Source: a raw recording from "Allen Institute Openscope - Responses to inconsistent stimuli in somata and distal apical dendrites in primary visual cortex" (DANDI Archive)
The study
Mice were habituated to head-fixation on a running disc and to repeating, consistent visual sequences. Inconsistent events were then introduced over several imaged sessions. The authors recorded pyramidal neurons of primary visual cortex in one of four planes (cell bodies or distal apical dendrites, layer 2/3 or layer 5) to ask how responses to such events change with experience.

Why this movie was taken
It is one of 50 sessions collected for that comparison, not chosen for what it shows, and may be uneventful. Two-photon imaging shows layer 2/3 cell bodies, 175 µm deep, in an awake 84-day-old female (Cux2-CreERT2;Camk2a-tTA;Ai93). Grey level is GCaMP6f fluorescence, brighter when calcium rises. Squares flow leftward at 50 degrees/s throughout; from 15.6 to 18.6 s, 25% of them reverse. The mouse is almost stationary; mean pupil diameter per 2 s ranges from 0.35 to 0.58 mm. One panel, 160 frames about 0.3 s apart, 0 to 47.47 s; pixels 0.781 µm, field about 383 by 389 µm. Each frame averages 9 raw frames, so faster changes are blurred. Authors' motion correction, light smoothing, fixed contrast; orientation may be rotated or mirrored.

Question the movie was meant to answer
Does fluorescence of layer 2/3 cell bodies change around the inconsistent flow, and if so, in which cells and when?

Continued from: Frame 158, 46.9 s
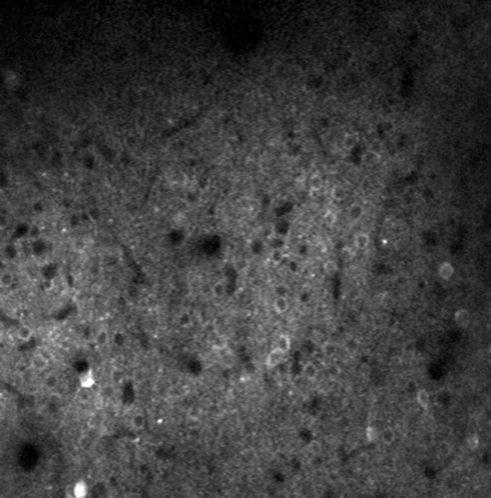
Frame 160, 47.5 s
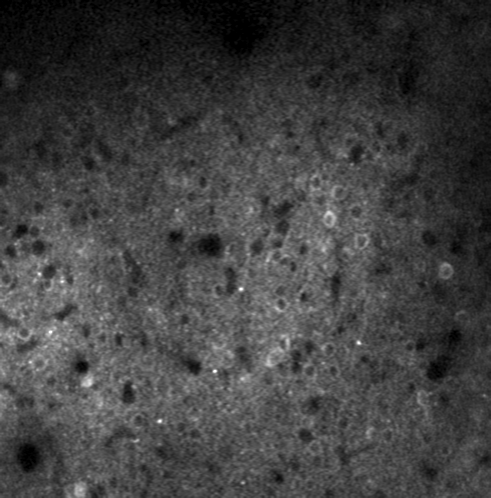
Two left-hand pyramidal cells finish their bursts while the flow remains consistent. The burster beside the dark gap is still very bright at 47.2 s but only a pale patch by 47.5 s, and the lower-edge cell fades over the same 0.6 s. This fits GCaMP6f decay after spiking slowed. Since the burster clears this quickly here, its lingering glow after 36.4 s came from continued spiking rather than from sensor in its nucleus.

A ring cell in the upper-right group brightens at 47.2 s and stays bright, its nucleus dark, while the lower-right soma and its process fade. A few scattered puncta appear by 47.5 s, probably boutons or dendrites crossing the plane; the neuropil is near rest.

Across the movie, the largest shared rise surrounded the reversal, but it started before it, and a somewhat smaller one came at 45.1 to 46.3 s with no flow change. Several cells brightened within about a second of the reversal. One upper-edge cell had its only strong burst then, whereas the ring cell burst again at 37.0 and 44.5 s. Repeated events, compared at matched arousal, would be needed to establish a response.

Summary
Layer 2/3 pyramidal neurons combine visual drive, recurrent input and feedback, and inhibition probably helps keep their firing sparse. Spikes open calcium channels, and GCaMP6f turns bursts into brightening of the soma and sometimes its dendrites. For most of the movie single cells fired brief bursts at different times while the neuropil stayed within a few percent of rest. Two shared rises broke that pattern. The larger built from 14.6 s, reached about 12% by 15.2 s, before the reversal at 15.6 s, peaked near 14% at 16.1 s and ended by 19.1 s. Around 16.4 to 16.7 s more cells were lit than at any other time, among them two upper-edge cells and a ring cell with three lit dendrites. The smaller rise, about 11% at 45.4 s, came under consistent flow. A burster beside a dark gap fired throughout, with its whole dendritic fan lit at 8.1, 21.5 and 36.4 s, but was silent from 13.4 to 18.8 s.

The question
The movie answers this partly. Fluorescence did change around the inconsistent flow, in the neuropil across the field and in about ten cells. The neuropil rise began before the reversal, while the mouse moved slightly and its pupil widened, so arousal is a plausible cause; only the last few percent, and the extra cells at 16.1 to 16.7 s, have timing that fits a response. One upper-edge cell is the best candidate: its only strong burst began by 16.1 s. The ring cell is weaker evidence, because it was active at 15.2 s and burst again at 37.0 and 44.5 s. In a session from another, running mouse, a shared rise of similar size began only after the reversal, so such responses can be seen by this method. One event with display clipping cannot separate vision from arousal, or exclude small or suppressive responses; repeated reversals and unclipped traces are needed.

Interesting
1. Both large neuropil rises came as the pupil widened, one with slight movement and one without. Arousal may lift layer 2/3 input as a whole; in other work noradrenergic and cholinergic activity leads dilation (PMC5105162). Confidence is low to moderate, since outside the first rise pupil and neuropil were not correlated at 2 s resolution; pupil traces at frame rate over a full session would test it.

2. The ring cell, a central ring cell and a bright point with a tapering process lit together at 37.0 and 44.5 s; the process also lit with the ring cell at 15.2 and 20.6 s. They may be one small connected group, or the process may be the ring cell's own branch. Confidence is moderate; correlations over a full session and a depth stack tracing the process would separate these.

3. The burster and lower-edge cell, about 90 µm apart, rose together at 8.1, 31.3 and 36.4 s, but the burster fired alone at 21.5 s and the lower-edge cell without it at 42.4 s. They may share input or weak connections. Confidence is low, as their correlation only modestly exceeds that of time-shifted traces; longer recordings with pupil and running as covariates would help.

